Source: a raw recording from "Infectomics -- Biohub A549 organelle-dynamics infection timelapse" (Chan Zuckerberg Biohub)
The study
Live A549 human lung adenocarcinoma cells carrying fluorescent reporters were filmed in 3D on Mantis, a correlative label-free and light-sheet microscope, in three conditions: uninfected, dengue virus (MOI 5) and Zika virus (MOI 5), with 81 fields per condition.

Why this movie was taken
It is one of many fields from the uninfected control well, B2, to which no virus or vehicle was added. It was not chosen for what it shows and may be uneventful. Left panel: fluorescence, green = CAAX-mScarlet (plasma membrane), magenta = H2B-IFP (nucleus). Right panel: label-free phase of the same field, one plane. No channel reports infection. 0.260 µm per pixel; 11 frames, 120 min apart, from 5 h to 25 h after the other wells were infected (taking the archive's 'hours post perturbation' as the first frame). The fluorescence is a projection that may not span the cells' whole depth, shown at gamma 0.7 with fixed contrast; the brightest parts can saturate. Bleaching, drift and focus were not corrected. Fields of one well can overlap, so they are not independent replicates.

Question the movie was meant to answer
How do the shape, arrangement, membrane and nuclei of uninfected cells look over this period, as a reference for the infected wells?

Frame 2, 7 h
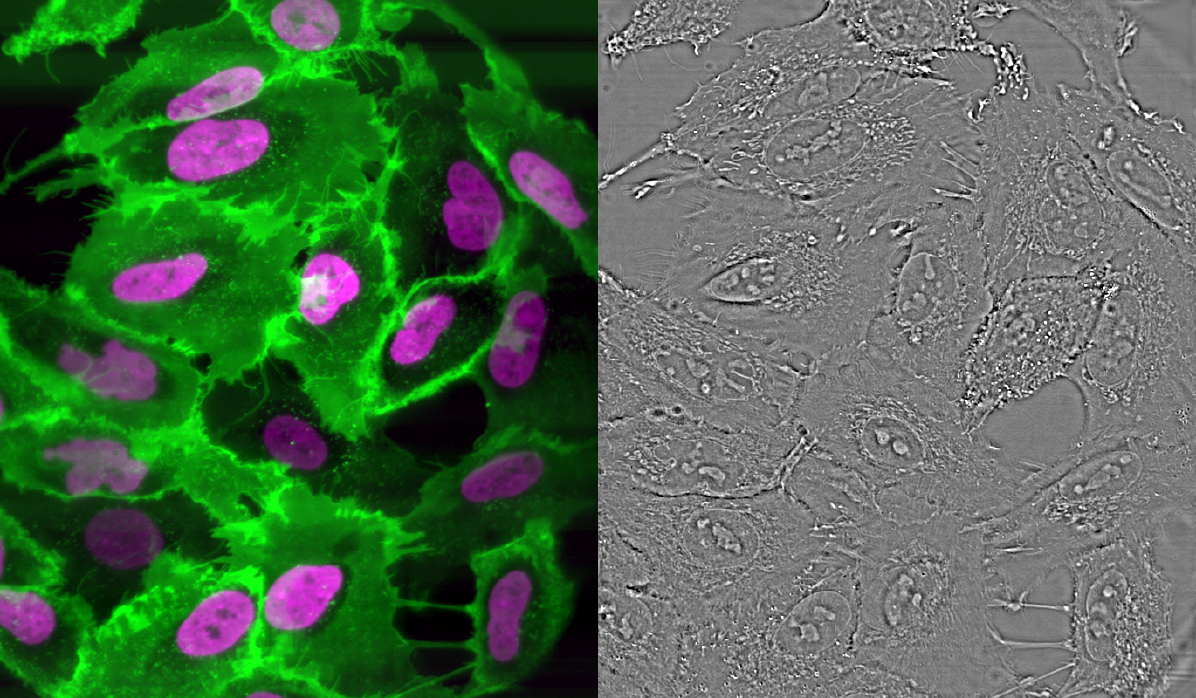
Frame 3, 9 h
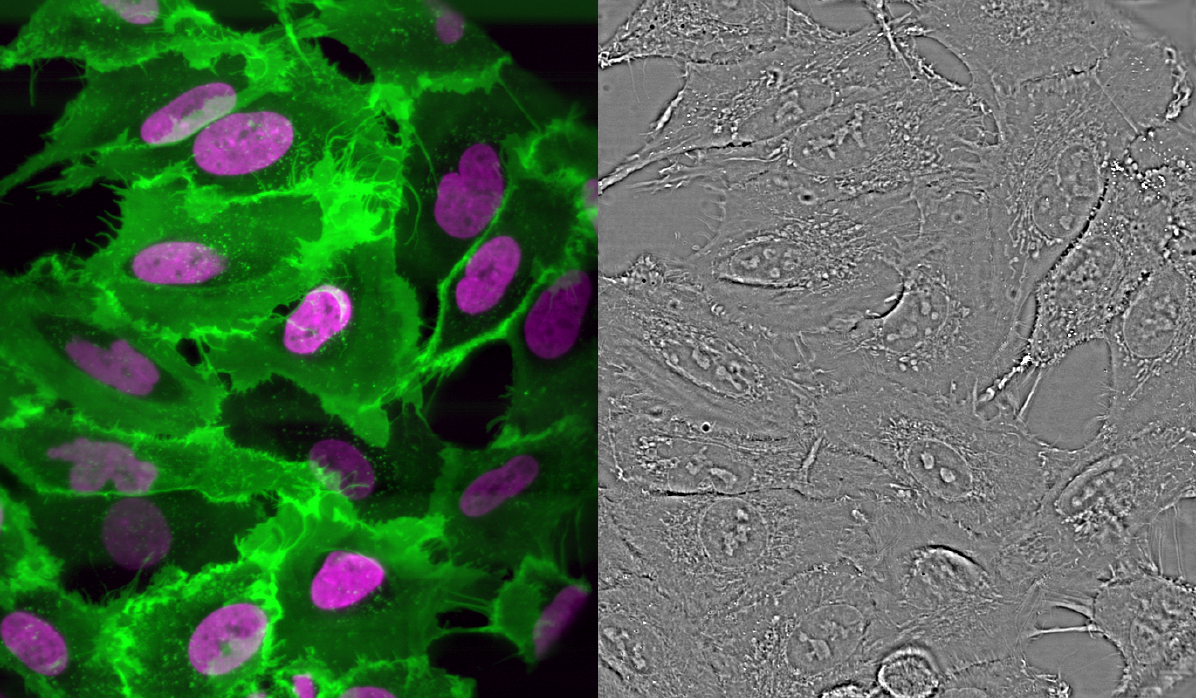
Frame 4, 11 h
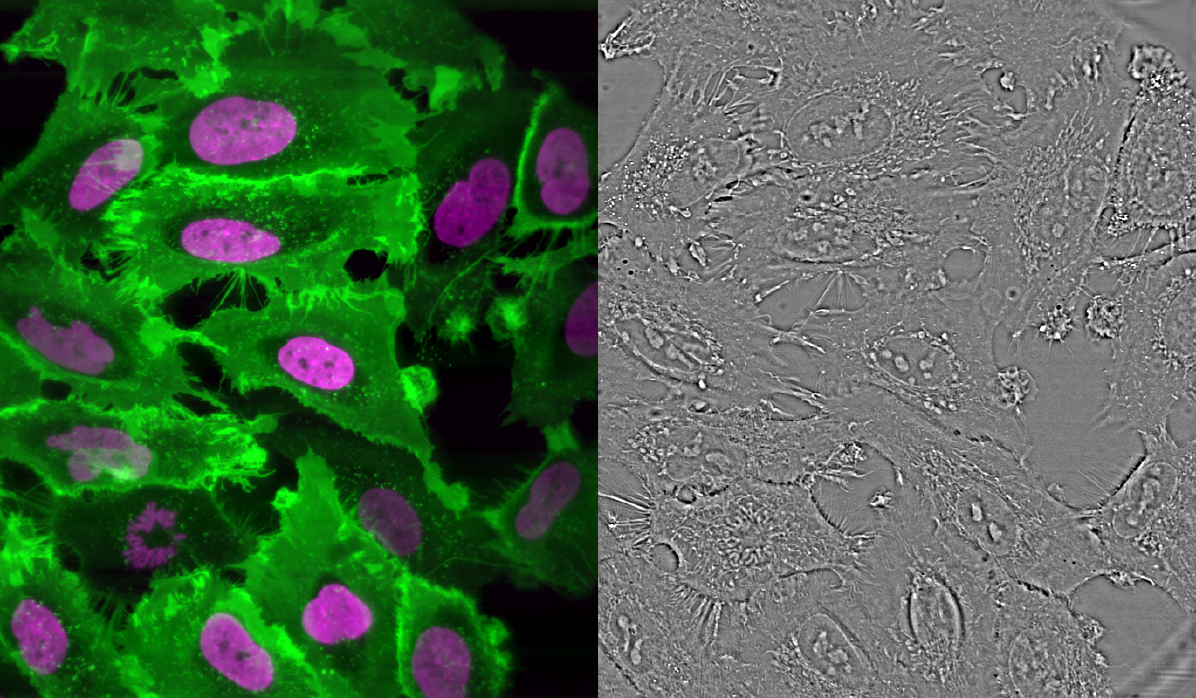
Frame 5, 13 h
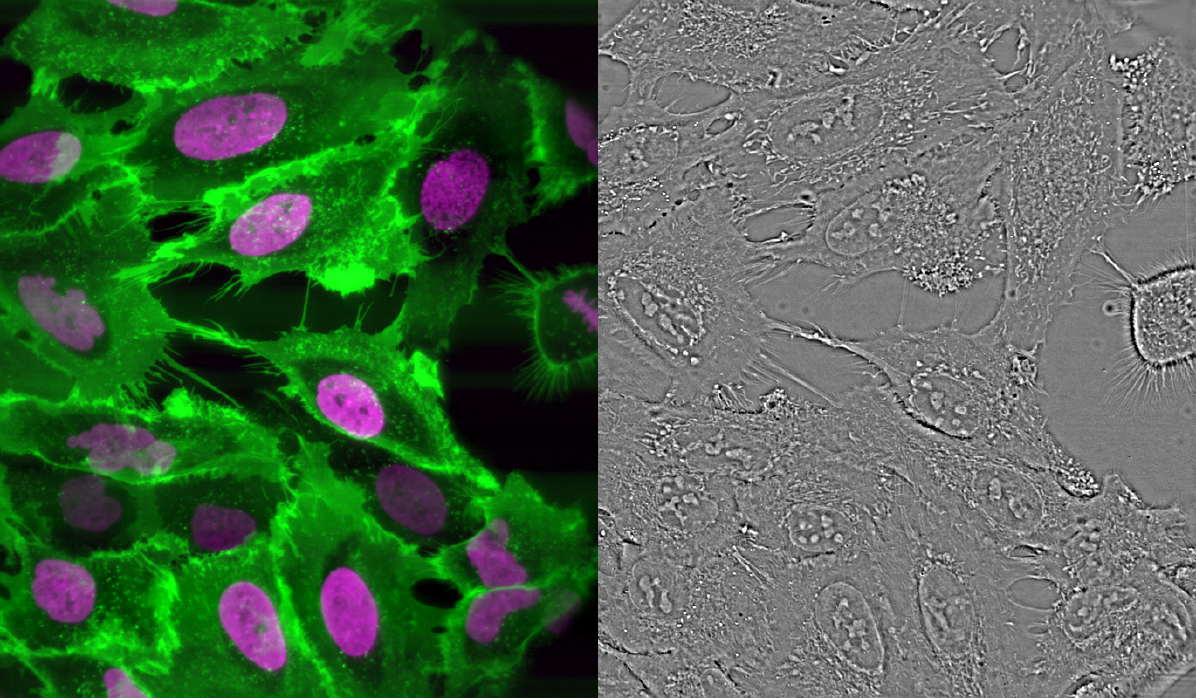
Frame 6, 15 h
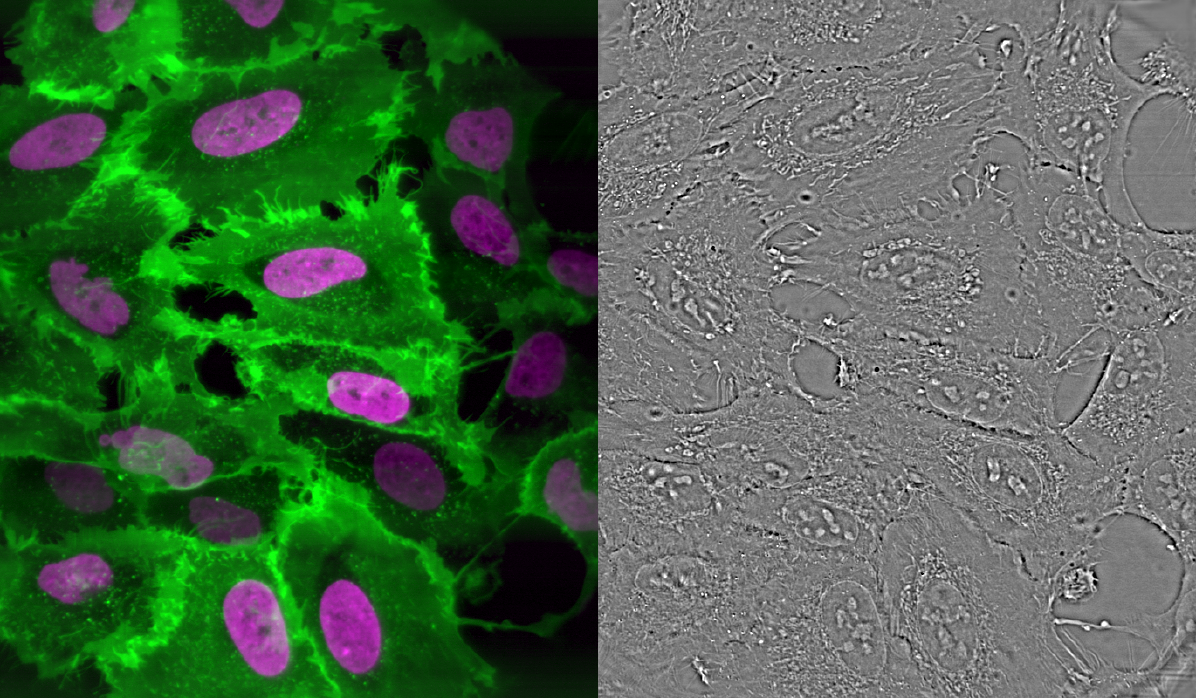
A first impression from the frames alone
A satellite H2B body stays at one nuclear pole for about 18 h while its chromatin look changes from ring to compact to dim. Frames: a bead about 3 µm across is present at the lower lobed nucleus from 7 h to 25 h. It looks like a dim-centred ring at 11-19 h, is compact and brighter than the nucleus at 21-23 h, and is dim beside a narrow-looking neck at 25 h. It stays at the same end while the nucleus moves and its main cleft smooths. Known: nuclear blebs usually hold less DNA than the nucleus, while micronuclei can condense or lose envelope integrity. Inference: a long-lived micronucleus or bleb that changes compaction, perhaps through rupture and repair or a change in tethering, without virus. Rotation or depth change in the projection could mimic the brightness switch.

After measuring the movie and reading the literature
Nuclear bead looks hollow, brightens, then dims
In one uninfected lung cancer cell, a 3-micrometre bead of chromatin at the end of a lobed nucleus was present for 18 hours, slowly came to look hollow, was 1.6 to 1.8 times brighter in two of ten images, and then dimmed again; a change of angle or depth could still explain the brightening.

The deciding test could not be run: whether the bead's brightening survives integration through the raw z-stack. Only a projection of unknown type and depth is available, and such a projection could have produced the brightening. What follows is one bead on one nucleus.

The bead, about 3 µm wide, sits at one pole of a deeply lobed A549 nucleus in the uninfected well. At 5 h that pole is a finger-like lobe; from 7 to 25 h a separate bead is there in 10 of 10 frames and follows the nucleus. The first reader saw this correctly.

Measurement corrects two points. First, the ring is not a fixed state. With gamma removed, centre-to-rim brightness falls from about 1.0 at 7-9 h to 0.65 at 19 h. Early frames are softer, so only the fall from 0.84 to 0.65 at 13-19 h, at steady sharpness, is secure. Second, the 'compact' bead at 21 h is brighter and filled but not smaller. Its 90th percentile goes from 0.94 of the nucleus to 1.53 and 1.73, then 1.06. Its integral is 69-98 nucleus-pixels at 11-19 h, 158 at 21 h and 76 at 25 h; the 23 h value cannot be separated from the nucleus, so the rise in total rests on one frame.

Saturation, bleaching and focus are poor explanations: nothing is saturated, the nucleus is steady, and blur makes the 19 h bead dimmer. None of four comparison beads in two same-well movies jumped and returned. But one rose gradually from 0.87 to 1.30, another was near 1.5 throughout, and frames where a bead lay over its nucleus were left out. Small persistent bodies also occur in the dengue field, so nothing is specific to uninfected cells.

Geometry is nearly as likely as a real change. At 21 h the bead shifts, becomes oval and shows a partial gap; it is back at the pole at 25 h. Tilt alone would conserve a full-depth sum, but limited depth or a maximum projection would not. I give a real chromatin change about 45% and geometry about 43%. Rupture, repair and tethering are untested.

Long-lived blebs, interphase buds and brightness differences between micronuclei are known (PMC13761373, PMC2851613). The nearest paper, PMC13750403, follows H2B hourly in three stable blebs; the passages read show no such reversible course. The record reports nothing on it.

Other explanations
1. Geometry or projection (about 43%): the bead rolls, stands on edge or moves into better-sampled depth in a projection of limited depth or maximum type. For: position, shape and gap change exactly when it brightens, and it returns to the pole when it dims; the phase outline is lost at the same time. A disc or asymmetric shell seen at another angle would also turn a ring into a bright spot. The overlap check of projection type was inconclusive. Against: tilt alone conserves the total in a full-depth sum; 0 of 4 other beads show such a jump, although their overlapping frames were left out.

2. A different small body at that place at 21-23 h (about 8%): debris or a second micronucleus. Against: one body only in each frame, at about the expected place; no distinct CAAX object noticed.

3. Focus, bleaching, saturation or gamma (about 4%): not supported as main cause, by linearisation, steady nucleus, no saturation and the blur test.

4. For the ring: a nucleolus-like core, chromatin at the rim of a swelling bleb, or membrane in the core (ER is enriched in the core of collapsed micronuclei, PMC6465242). Not distinguishable; no clear growth in diameter, which weakens swelling.

5. Bleb versus micronucleus: not decidable. Rim density below the nucleus and the apparent bridge favour a bleb or bud; the gap at 21 h permits a detached or thinly tethered body.

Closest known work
NEAREST: PMC13750403 (opened at passages): H2B-mCherry in nuclear blebs, including hourly time-lapse of three stable non-rupturing blebs; H2B bleb-to-body 0.58. Same: H2B in a long-lived bleb over time. Differs: no rise above nuclear density and return in the passages read. Left as possibly new: the time course of hollowing, brightening and dimming in one bud, if it is not geometry.

PMC2851613 (opened at passages): HeLa H2B-GFP under hydroxyurea; 43% (147/344) of buds arise by protrusion of interphase nuclei; condensation of micronuclei judged by H2B brightness differs with origin. Same: origin and readout. Differs: no reversible change in one bud in passages read.

PMC13761373 (opened at passages): NLS-GFP time-lapse; HT1080 blebs last 13.1 ± 1.3 h and blebs rupture repeatedly. Same: longevity. Differs: rupture readout, no such H2B course in passages read.

PMC7502055 (opened at passages): HeLa-H2B-GFP micronuclei mostly persist unaltered.

PMC3206950 (opened at passages): interphase budding with a chromatin stalk, lamin B1-negative; minutes, with cytoplasmic blebbing.

PMC6465242 (opened at passages): membrane in the core of collapsed micronuclei.

PMC8605325, PMC8080619, PMC11445188 (opened at passages): micronucleus rupture background; no matching course seen.

PMC11883270 (abstract only): DNA density in blebs about half the nucleus.

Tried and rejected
Watershed splitting gave unreliable areas at f3 and f10 and merged neighbouring nuclei; its integral for f10 was not used. A first radial-profile run was off-centre in some frames and was replaced by a fit, whose f10 fit failed. Cut integration replaced mirrored half-integrals (f9 194 against 94-123 at f4-f8, same direction), again excluding f10. A small-body detector gave many mitotic and nuclear-edge false hits and found few of the comparison beads, so it is a gallery and not a count; it did recover the main bead in all frames 2-11. The overlap test of projection type was inconclusive. Searches for ring-shaped micronuclei or rupture-linked compaction found no direct match. My first draft said no long-lived body was noticed in the dengue field; small bodies beside one multilobed nucleus are in fact present there across frames, so that contrast is withdrawn.

